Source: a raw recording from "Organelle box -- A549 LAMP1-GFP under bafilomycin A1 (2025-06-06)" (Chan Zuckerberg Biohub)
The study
Live A549 human lung adenocarcinoma cells, GFP-tagged at the endogenous LAMP1 gene, were given bafilomycin A1 (5 or 50 nM), which blocks lysosomal acidification, or the vehicle DMSO, about 3 h or 20 h before spinning-disk confocal imaging. Each of the six conditions has nine fields.

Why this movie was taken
It is one field of many in a collection comparing dose and treatment time; it was not chosen for what it shows. Cells are uninfected, in well 03, given 50 nM bafilomycin A1 20 h before the first frame. Top left: LAMP1-GFP (lysosome marker); top right: brightfield, one plane; bottom left: nuclear stain; bottom right: merge, GFP green and nuclei magenta. Only four frames, at 20, 21.65, 22.65 and 23.65 h after treatment; 0.349 µm per pixel. GFP is a maximum projection that may not span the whole cell depth. Fluorescence is shown at gamma 0.7 with fixed contrast; the brightest parts can saturate. Bleaching, drift and focus are uncorrected. Cells can move, divide or detach unseen between frames, and fields of one well may overlap.

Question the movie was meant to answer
How are LAMP1-GFP signal, its distribution and the cells' appearance between 20 and about 24 h of 50 nM bafilomycin A1, and do they change over the four frames?

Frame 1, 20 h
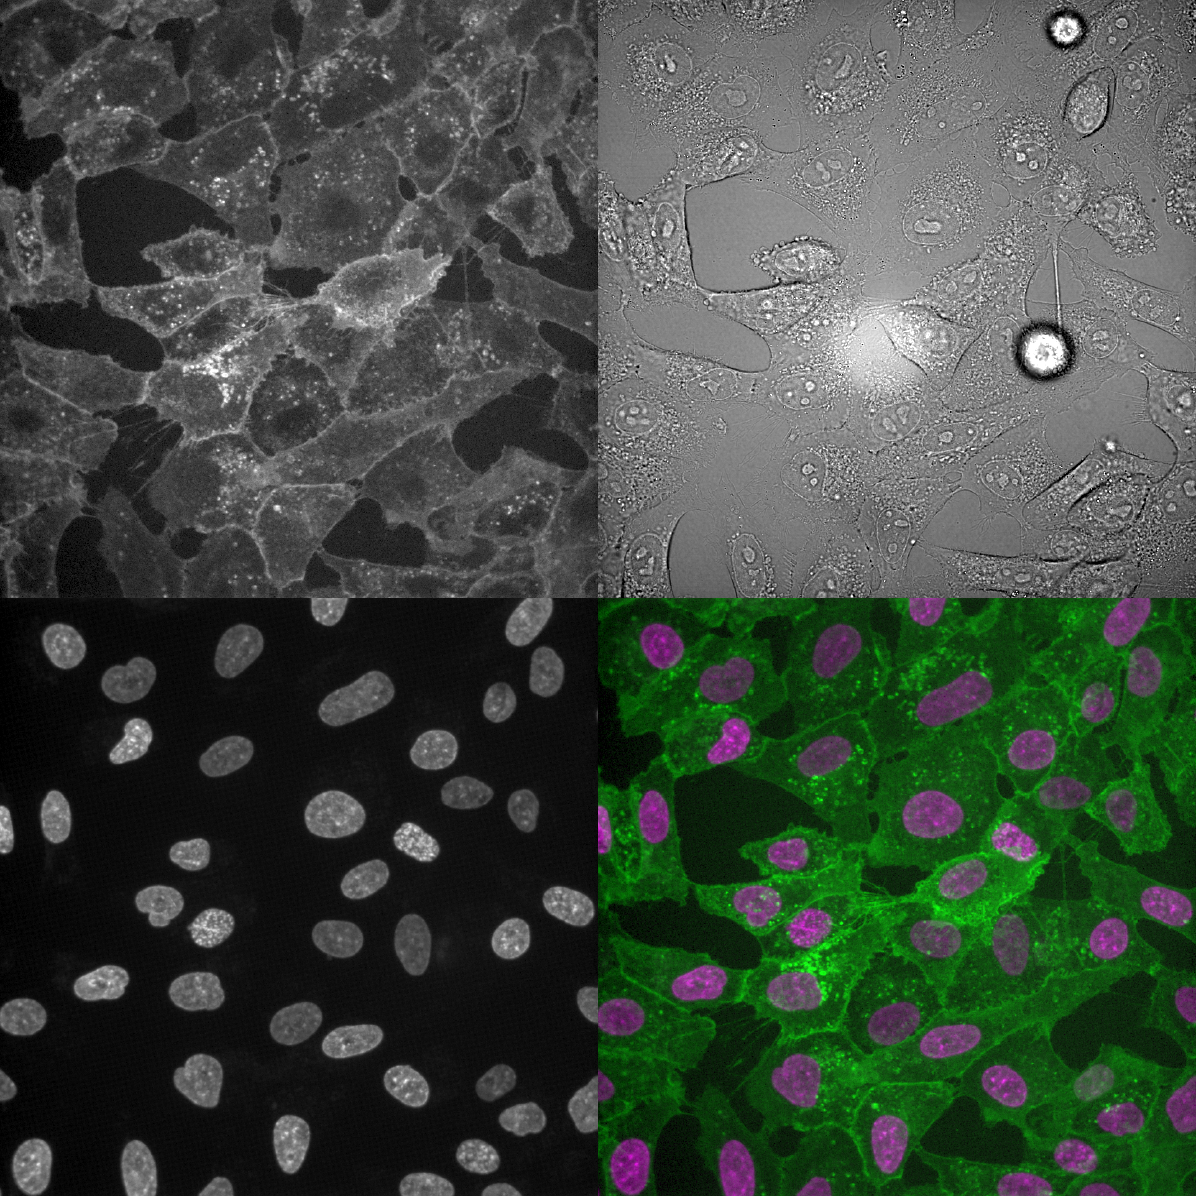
These A549 lung adenocarcinoma cells carry GFP on endogenous LAMP1, a heavily glycosylated protein of the late endosome and lysosome membrane. Normally, LAMP1 leaves the Golgi and reaches lysosomes directly or, mostly, through the plasma membrane and endocytosis (PMC13193097), while the V-ATPase pumps in protons so that hydrolases can digest endocytic and autophagic cargo. Bafilomycin A1 blocks that pump, so the experiment asks what happens to the compartment when acidification, and with it most digestion, is prevented for about a day.

At 20 h the cells remain mostly spread and attached, with intact interphase-like nuclei and prominent nucleoli, but their LAMP1 is distributed abnormally. Two vehicle fields at the same hour show a dense perinuclear cluster of bright lysosomes in nearly every cell and only faint edges. Here puncta are sparser, scattered and very uneven between cells, while cell borders and fine protrusions stand out over a haze about one and a half times as bright. Puncta hold about 2% of the signal, against 3 to 4% in vehicle. A larger surface or non-lysosomal pool fits, probably from lysosomal exocytosis, blocked delivery of endocytosed LAMP1 or altered recycling, though each treatment is one well and this one is more crowded. Perinuclear granules in brightfield are no guide to undigested cargo, since vehicle cells have them too. Two nuclei have coarsely clumped chromatin, possibly early prophase or stress. Two rounded, refractile bodies may be detached or dying cells.

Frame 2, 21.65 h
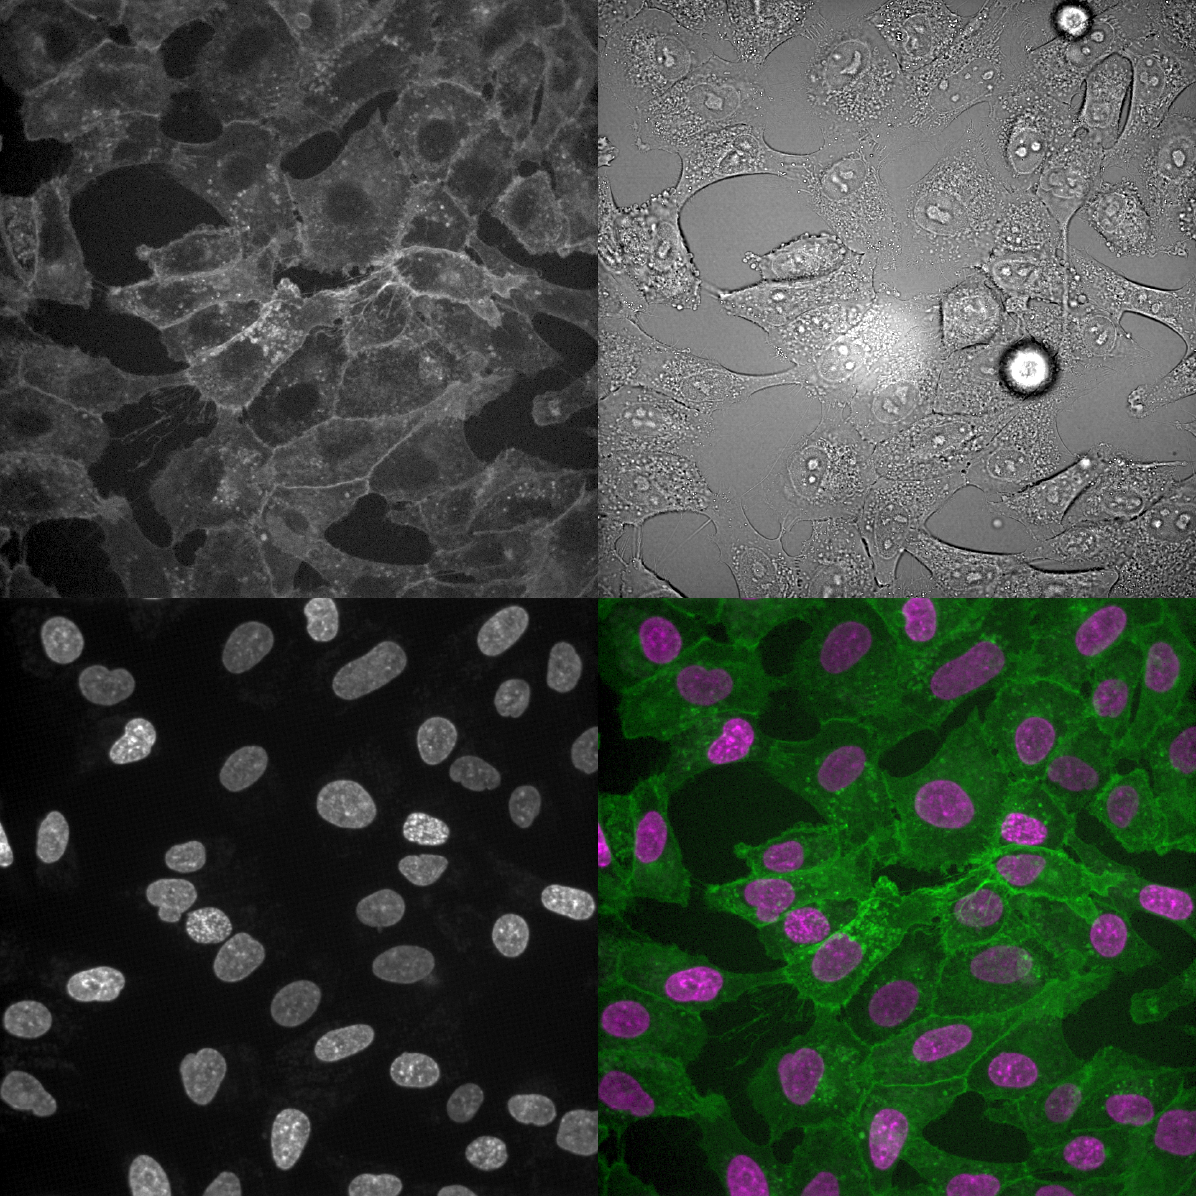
The cells stay attached and motile under the V-ATPase block, while LAMP1 puncta become fainter and fewer across most of the field and cell borders and protrusions remain clearly outlined. The haze dims by about a tenth and the share of signal in puncta falls by about a third. If real, this would suit lysosomes losing LAMP1 to the surface or dispersing out of their clusters. However, vehicle fields also dim and lose punctate share over this interval, by anything from a few per cent to nearly two-fifths, so bleaching or a focal shift could produce much of it and I would not call it LAMP1 loss.

Several central cells have migrated. The brightest one at 20 h appears to have carried its nucleus roughly 20 µm, about 12 µm per hour, against a median of about 4 µm for the sheet. Its neighbour's nucleus has moved nearly as far alongside it, and that neighbour now has sharper, angular contours in brightfield, so it is beginning to thicken. LAMP1-bearing strands cross the area the bright cell left, probably retraction fibres or the trailing edge. Actin-driven movement therefore remains possible in this cell line, although V-ATPase inhibitors halved migration in a prostate cancer line (PMC5703614).

The two coarsely clumped nuclei persist with the same texture, which makes the early-prophase reading unlikely, since prophase normally lasts well under 1.65 h. A stable chromatin state, perhaps stress or G2 delay, fits better. No mitosis or new nuclear fragmentation is visible.

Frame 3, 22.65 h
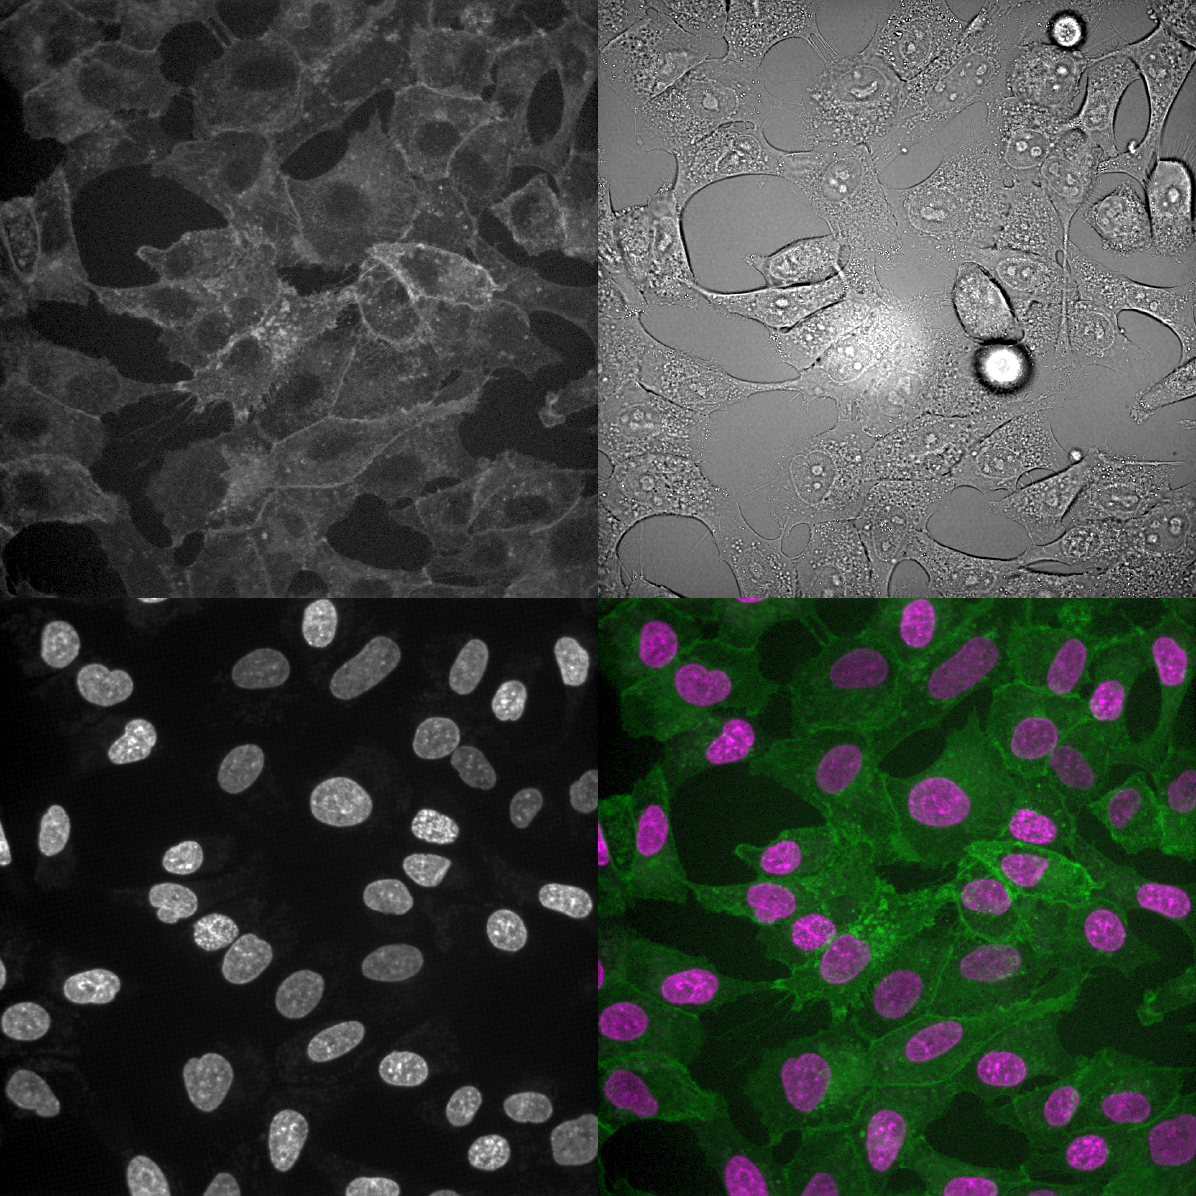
The cells keep remodelling their edges under V-ATPase block but crawl more slowly, with a median nuclear shift of under 2 µm in this hour and no visible mitosis or nuclear fragmentation. Vehicle cells move about as little, so the slowing need not be the drug. The bright-edged central cell has nearly stopped. Some strands behind it remain, and a clearer LAMP1 outline now rings its neighbour, which has thickened further and become sharply contoured in brightfield. Another cell at the right margin has also thickened. Both seem to keep intact nuclei, so contraction or partial loosening of adhesion is likelier than mitotic rounding. The change is not one-way: near the upper right, a spindle-shaped cell that had been thick at the earlier times has flattened and respread, while gaps open between its neighbours. A puncta-rich cell has replaced its smooth lower border with a spiky fringe, probably retraction fibres or new protrusions.

LAMP1 dims again in puncta, borders and haze alike, as it also does in vehicle fields, which favours GFP bleaching or a focal change over transfer from lysosomes to the surface. The nuclear stain moves the opposite way: most nuclei brighten, by a median of nearly a fifth without a change in area, and vehicle nuclei brighten as well, so continued dye uptake is likelier than chromatin compaction. Some puncta-rich cells persist. The two clumped nuclei remain unchanged, further supporting a stable chromatin state.

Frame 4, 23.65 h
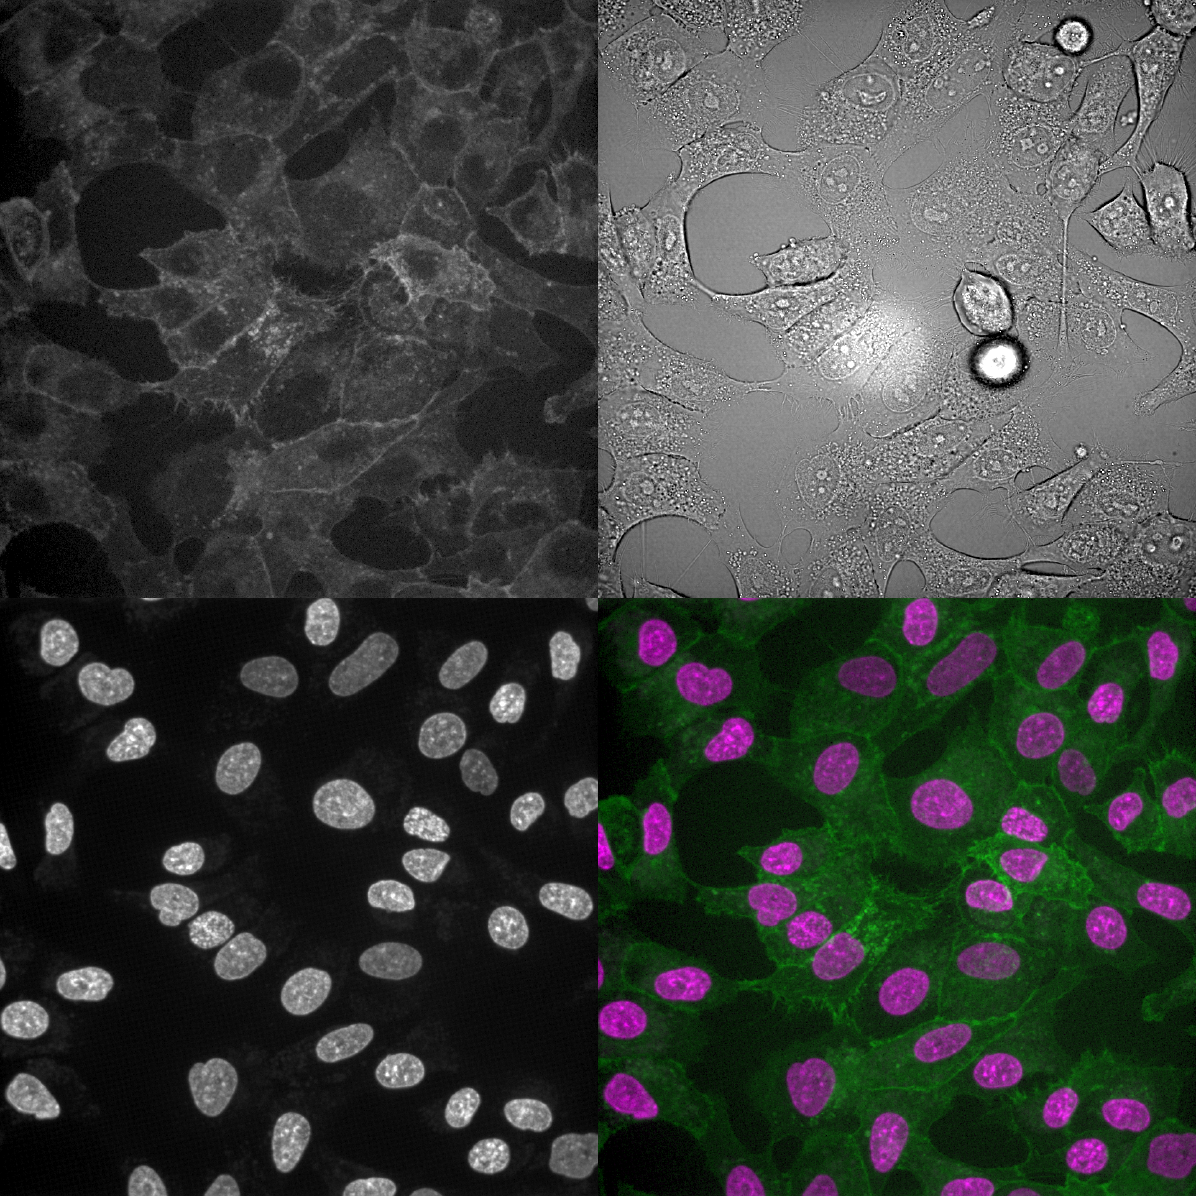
Individual cells are contracting and re-forming their edges, while the sheet as a whole stays attached nearly a day into V-ATPase block without a visible coordinated change. The thick central cell has drawn in further in brightfield, and its nucleus is slightly smaller and much brighter but unfragmented. The shrinkage is only about 7% this hour, and several nuclei in flat cells brighten just as much, so the brightness mainly reports stain uptake rather than condensation. Contraction or early detachment fits, with early death possible; chromatin remains enclosed, so mitosis is not supported. At the right margin, one cell has shrunk to an angular shape and its thickened neighbour has lost its smooth contour for pointed corners, suggesting it is still anchored. LAMP1-bearing spikes fringe these cells and one at lower right, probably retraction fibres or filopodia. Such contraction is not peculiar to bafilomycin: at the same hour almost every cell in one vehicle field is rounded and blebbing, and a second vehicle field has a few rounded cells. Imaging or handling stress is therefore a real alternative.

LAMP1 dims again, though borders and a dense cluster of puncta in one central cell persist. The share of signal in puncta no longer falls measurably, and vehicle fields dim too, so bleaching remains likely, with focus contributing; lysosomal LAMP1 loss is not shown. The two clumped nuclei keep their texture across all four frames.

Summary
LAMP1 normally lines late endosomes and lysosomes, where the V-ATPase supplies the acid that hydrolases need. Bafilomycin A1 stops the pump, so undigested cargo is expected to accumulate. At 20 h these A549 cells were mostly spread and attached, but LAMP1 puncta were sparse and uneven, and borders, protrusions and a diffuse haze carried much of the signal. Vehicle cells at the same hour instead held dense perinuclear clusters of bright puncta with faint edges. By 21.65 h puncta were fainter and fewer, while a bright central cell had apparently moved its nucleus about 20 µm and its neighbour had begun to thicken. At 22.65 h that neighbour was sharply contoured, as was a cell at the right margin, while another cell had respread. By 23.65 h the central one was more contracted, with an unfragmented nucleus, and the right-margin cells were angular and spiky. LAMP1 dimmed throughout and most nuclei brightened, as they also did in vehicle fields that stayed attached. No mitosis or nuclear fragmentation was visible. Movement and adhesion therefore still worked in most cells after nearly a day of treatment, while a few contracted.

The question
Largely answered for distribution, partly for change. The 20 h frame best shows the distribution: few, scattered puncta, outlined borders and bright haze. Puncta hold about 2% of the signal in this field and another of its well, against 3 to 4% in two 20 h vehicle fields, with a haze roughly one and a half times as bright. A 3 h, 50 nM field still looks punctate like vehicle, so the shift probably needs many hours. One well per condition and greater crowding here keep this an association. Over the four frames haze falls by about a third, and the punctate share falls mainly between 20 and 21.65 h. Vehicle fields also dim and lose punctate share, so bleaching and focus prevent me from calling this LAMP1 loss. Most cells stay attached in all four frames, with local contraction building from 21.65 h. Contraction is not drug-specific, since one vehicle field rounds almost completely by 23.65 h.

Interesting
First, the surface-rich LAMP1 pattern is already present at 20 h and differs from vehicle, so it formed before imaging. Lysosomal exocytosis is one explanation; another is that endocytosed LAMP1 fails to reach lysosomes and recycles, as happens when Arl8b is depleted in other cells (PMC13193097). Confidence is moderate for the pattern and low for the cause. Surface LAMP1 antibody on unpermeabilised cells, antibody uptake assays, full-depth stacks and replicate wells matched for density would test it.

Second, two nuclei keep coarsely clumped chromatin for 3.65 h. The persistence is clear, its cause is not: G2 delay, senescence or stress are candidates. At least one live DNA dye can itself cause DNA damage responses and G2 arrest (PMC5962532), though the stain here is not named. Phospho-histone H3, cyclin B1, a FUCCI reporter, γH2AX and unstained wells would separate these.

Third, no mitosis appears among roughly 40 nuclei in any frame. Bafilomycin arrests liver cancer cells in G1 (PMC5109251) and lowers intracellular iron in HeLa cells (PMC5391204), so a slowed cycle is plausible. But two 20 h vehicle fields, about 55 nuclei together, show no clear mitosis at their first frame either, while a 3 h vehicle field has two mitotic-looking cells among about 22. Confidence is low. Counts across all nine fields per condition, EdU labelling and iron rescue would test it.

